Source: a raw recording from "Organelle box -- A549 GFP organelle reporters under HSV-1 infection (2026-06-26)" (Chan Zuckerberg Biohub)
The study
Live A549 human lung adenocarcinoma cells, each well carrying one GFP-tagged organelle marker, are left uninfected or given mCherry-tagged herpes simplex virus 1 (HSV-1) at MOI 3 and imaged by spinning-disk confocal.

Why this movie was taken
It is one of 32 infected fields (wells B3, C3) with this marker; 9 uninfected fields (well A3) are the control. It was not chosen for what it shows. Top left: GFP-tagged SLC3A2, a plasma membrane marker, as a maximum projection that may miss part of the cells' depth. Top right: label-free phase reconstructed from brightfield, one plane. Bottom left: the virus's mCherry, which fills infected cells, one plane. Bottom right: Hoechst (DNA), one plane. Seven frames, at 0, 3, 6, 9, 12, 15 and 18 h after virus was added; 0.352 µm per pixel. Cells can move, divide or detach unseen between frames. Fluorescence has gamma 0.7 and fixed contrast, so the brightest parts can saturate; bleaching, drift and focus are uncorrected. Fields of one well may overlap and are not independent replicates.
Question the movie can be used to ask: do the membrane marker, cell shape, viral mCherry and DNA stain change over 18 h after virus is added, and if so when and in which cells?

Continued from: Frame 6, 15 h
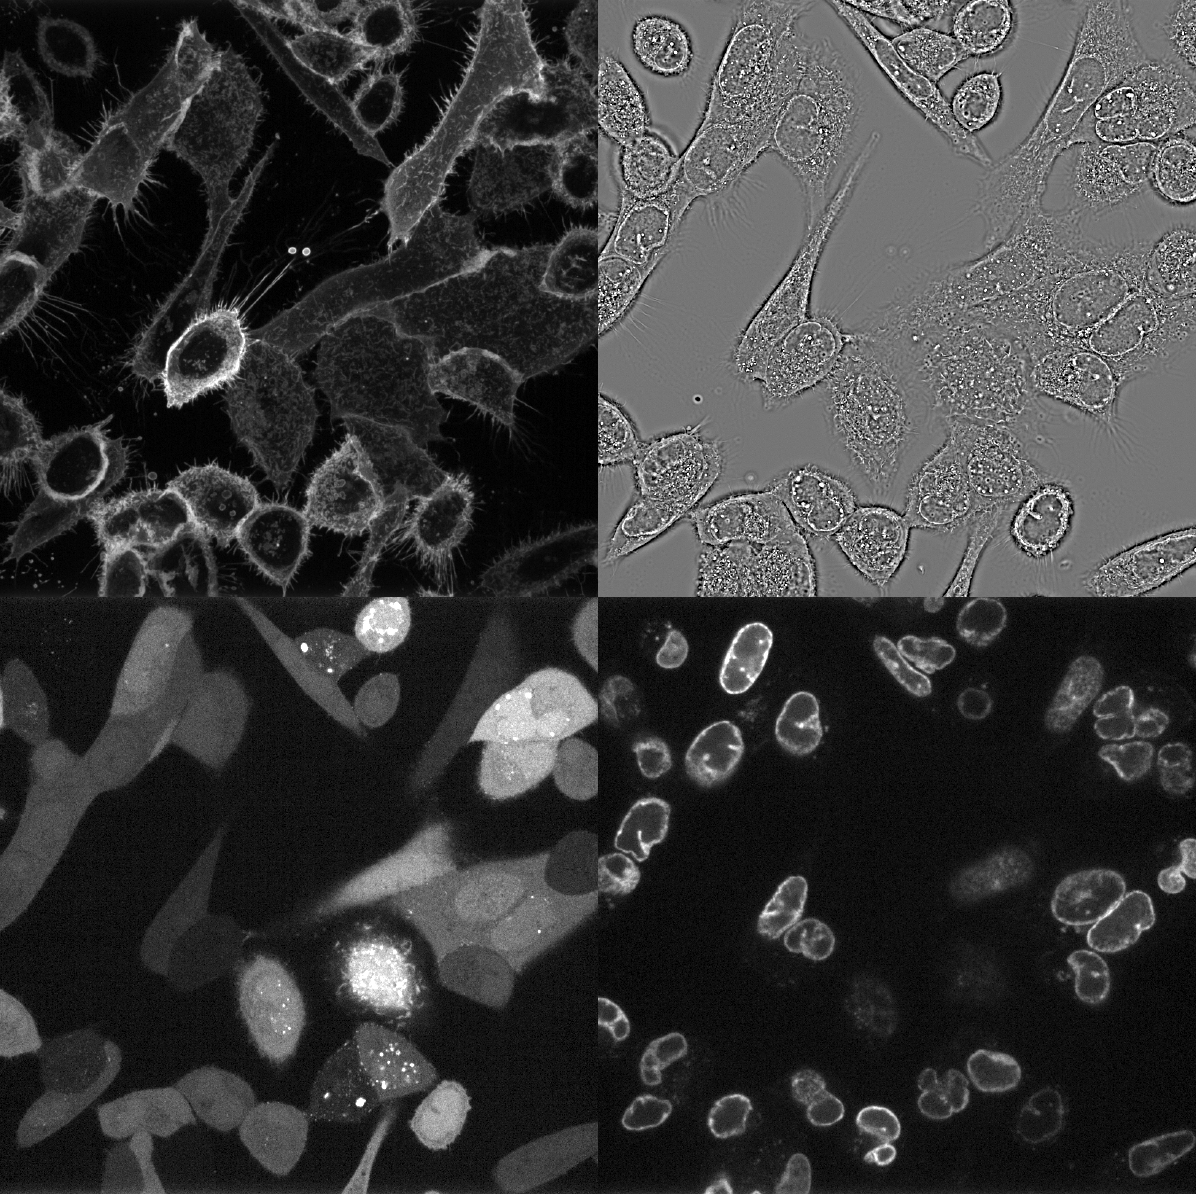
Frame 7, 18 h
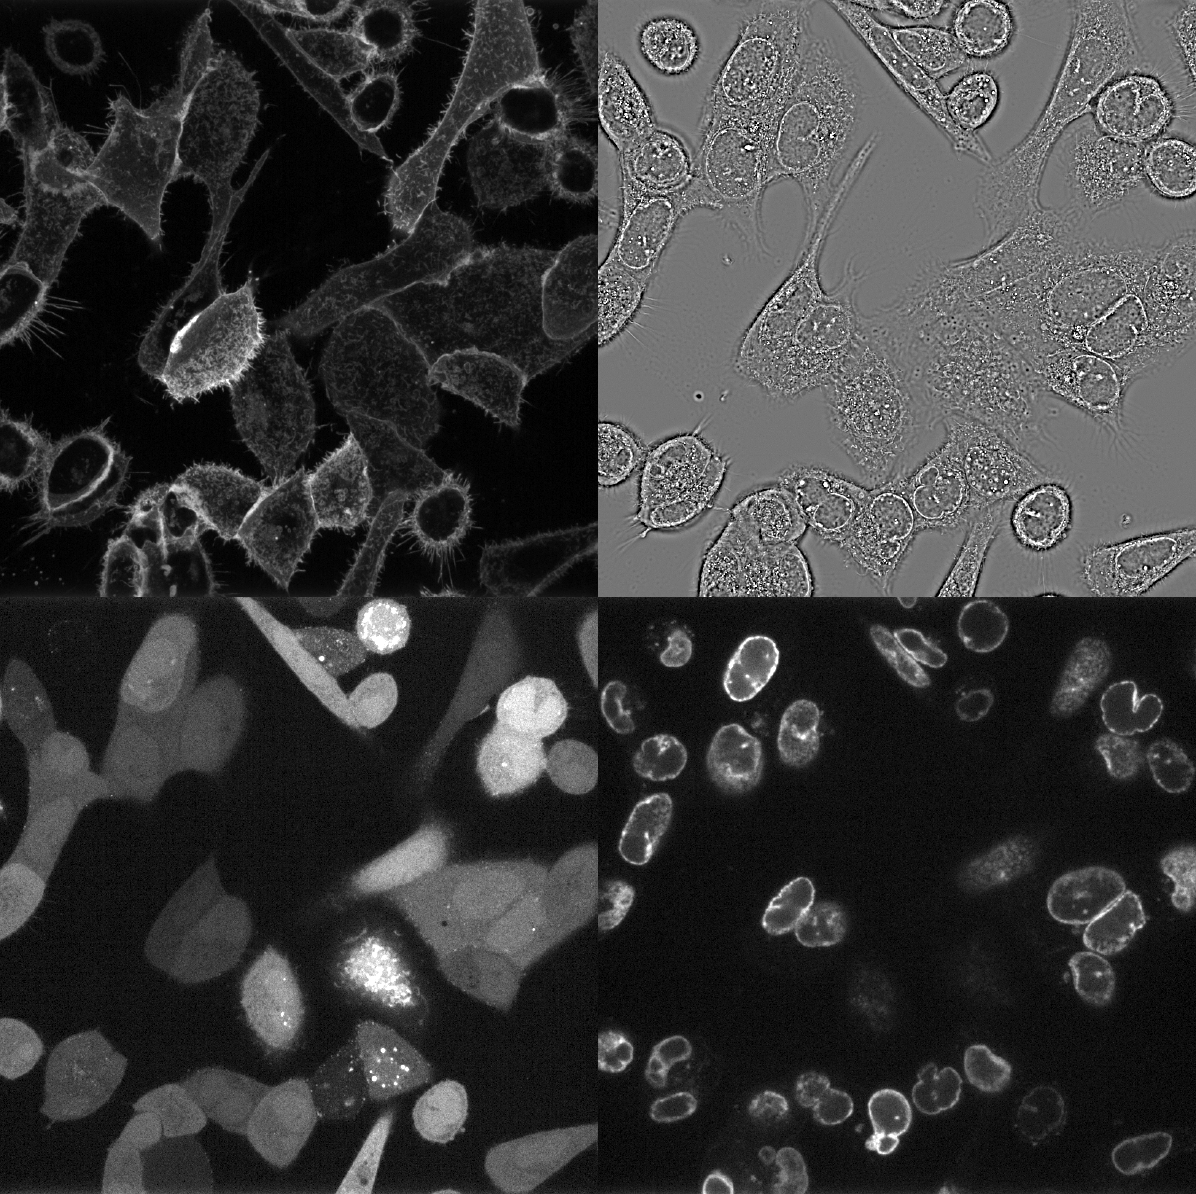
Infection keeps deepening between 15 and 18 h, and cell shape still moves both ways. The spindle cell at upper right of centre and its rounded neighbour brighten sharply in mCherry. The strongly SLC3A2-marked central cell also rises, yet it reverses its contraction: its long retraction fibres go and it spreads into a projection-covered body. Two other positive cells, one beside the large flat cell and one in the lower row, also flatten. Rounding is thus reversible even after expression starts, probably because adhesions can still re-form.

The upper-right cell does the opposite, rounding into a ball as its multilobed nucleus becomes one heart-shaped profile; folding or refocusing of one nucleus is a simpler reading than several nuclei.

The rounded cell at far upper left remains near mCherry background with a bent nucleus and scattered Hoechst specks, so it may be dying without detectable expression. The spread, elongated cell at upper right brightens slightly but keeps textured chromatin. SLC3A2 persists on positive cells, with no general lysis.

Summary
HSV-1 converts the nucleus into a replication site, while cells of the infected wells lose adhesion and their SLC3A2-marked membrane is rearranged. At 0 h the A549 cells formed a subconfluent sheet without detectable mCherry. By 3 h some cells retracted, and by 6 h the sheet had opened into separate cells anchored by retraction fibres; marked cover fell from about 87% of the field at 3 h to 55% at 18 h. One triangular cell expressed mCherry weakly at 3 h and strongly at 6 h. Expression spread widely by 9 h and deepened through 18 h, with the last cells starting at 15 h.

Chromatin rims around cleared interiors appeared in several nuclei by 6 h and became common by 9–18 h, consistent with expanding replication compartments; in other cells the chromatin shell likewise forms as these compartments grow [PMC6832731]. Shape stayed dynamic: the triangular cell contracted late, while other positive cells respread by 18 h. A compact cell and its large neighbour became one binucleate cell by 6 h, probably by fusion. SLC3A2 remained on infected cells but dimmed, and patches and rings of it appeared inside several cells from 12 h. The field showed no general lysis.

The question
Yes for all four, with limits. Shape changes from 3 h and is widespread at 6 h, often before detectable mCherry. Three uninfected fields instead filled in, from 59–68% cover to 92–98%, and two other infected fields, one from each infected well, opened up, so the retraction goes with infection; its mechanism is not shown. mCherry begins in one cell at 3 h, reaches much of the field by 9 h and nearly all visible cells by 18 h; one rounded upper-left cell stays near background. Hoechst moves to nuclear rims from 6 h, clearly by 15–18 h, mainly in positive cells. No mitotic figure appears in this field, while the uninfected fields show metaphase and anaphase cells and more nuclei over time, which fits an arrested cell cycle but could miss divisions between frames. SLC3A2 changes from continuous borders to retraction fibres and projections by 6 h. Its mean brightness over covered area halves by 18 h, as it nearly does in the other infected fields, against changes of −27% to +25% in uninfected ones. Bleaching alone therefore does not explain the fall, but rounded cells whose tops leave the projection could, so loss from the surface is not proven.

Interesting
1. *Rounding is reversible.* The strongly marked central cell contracts by 12 h, expresses mCherry at 15 h and partly respreads by 18 h. Infected cells may retain working adhesions. The shape reversal is clear; its mechanism is not. Imaging actin and paxillin every few minutes, with myosin inhibition and mock controls, would test it.

2. *Expression onset is staggered.* Cells become positive from 3 h to 15 h, wider than the spread of just over 3 h reported for synchronised Vero cells at MOI 5 [PMC5671993]. Late cells could have received few genomes, silenced them, or been infected by neighbours. The spread is clear; the cause is uncertain. Adding neutralising antibody after entry would test extracellular spread but could miss direct cell-to-cell transfer; counting incoming genomes would test dose.

3. *Marker and reporter both form internal bodies.* One flat cell right of centre holds dense mCherry granules from 9 h, while many positive cells remain diffuse; SLC3A2 rings about 3 µm wide appear in several lower cells by 15 h. These could be endosomes or lysosomes, viral assemblies or engulfed debris. In other work HSV-1 recruits CD98hc, the protein tagged here, to the nuclear membrane to help capsids leave the nucleus [PMC8146395]; no clear SLC3A2 nuclear rim shows in this projection. The bodies are visible; their identity is a guess. LAMP1, lamin and capsid staining, with z-stacks, would separate these.

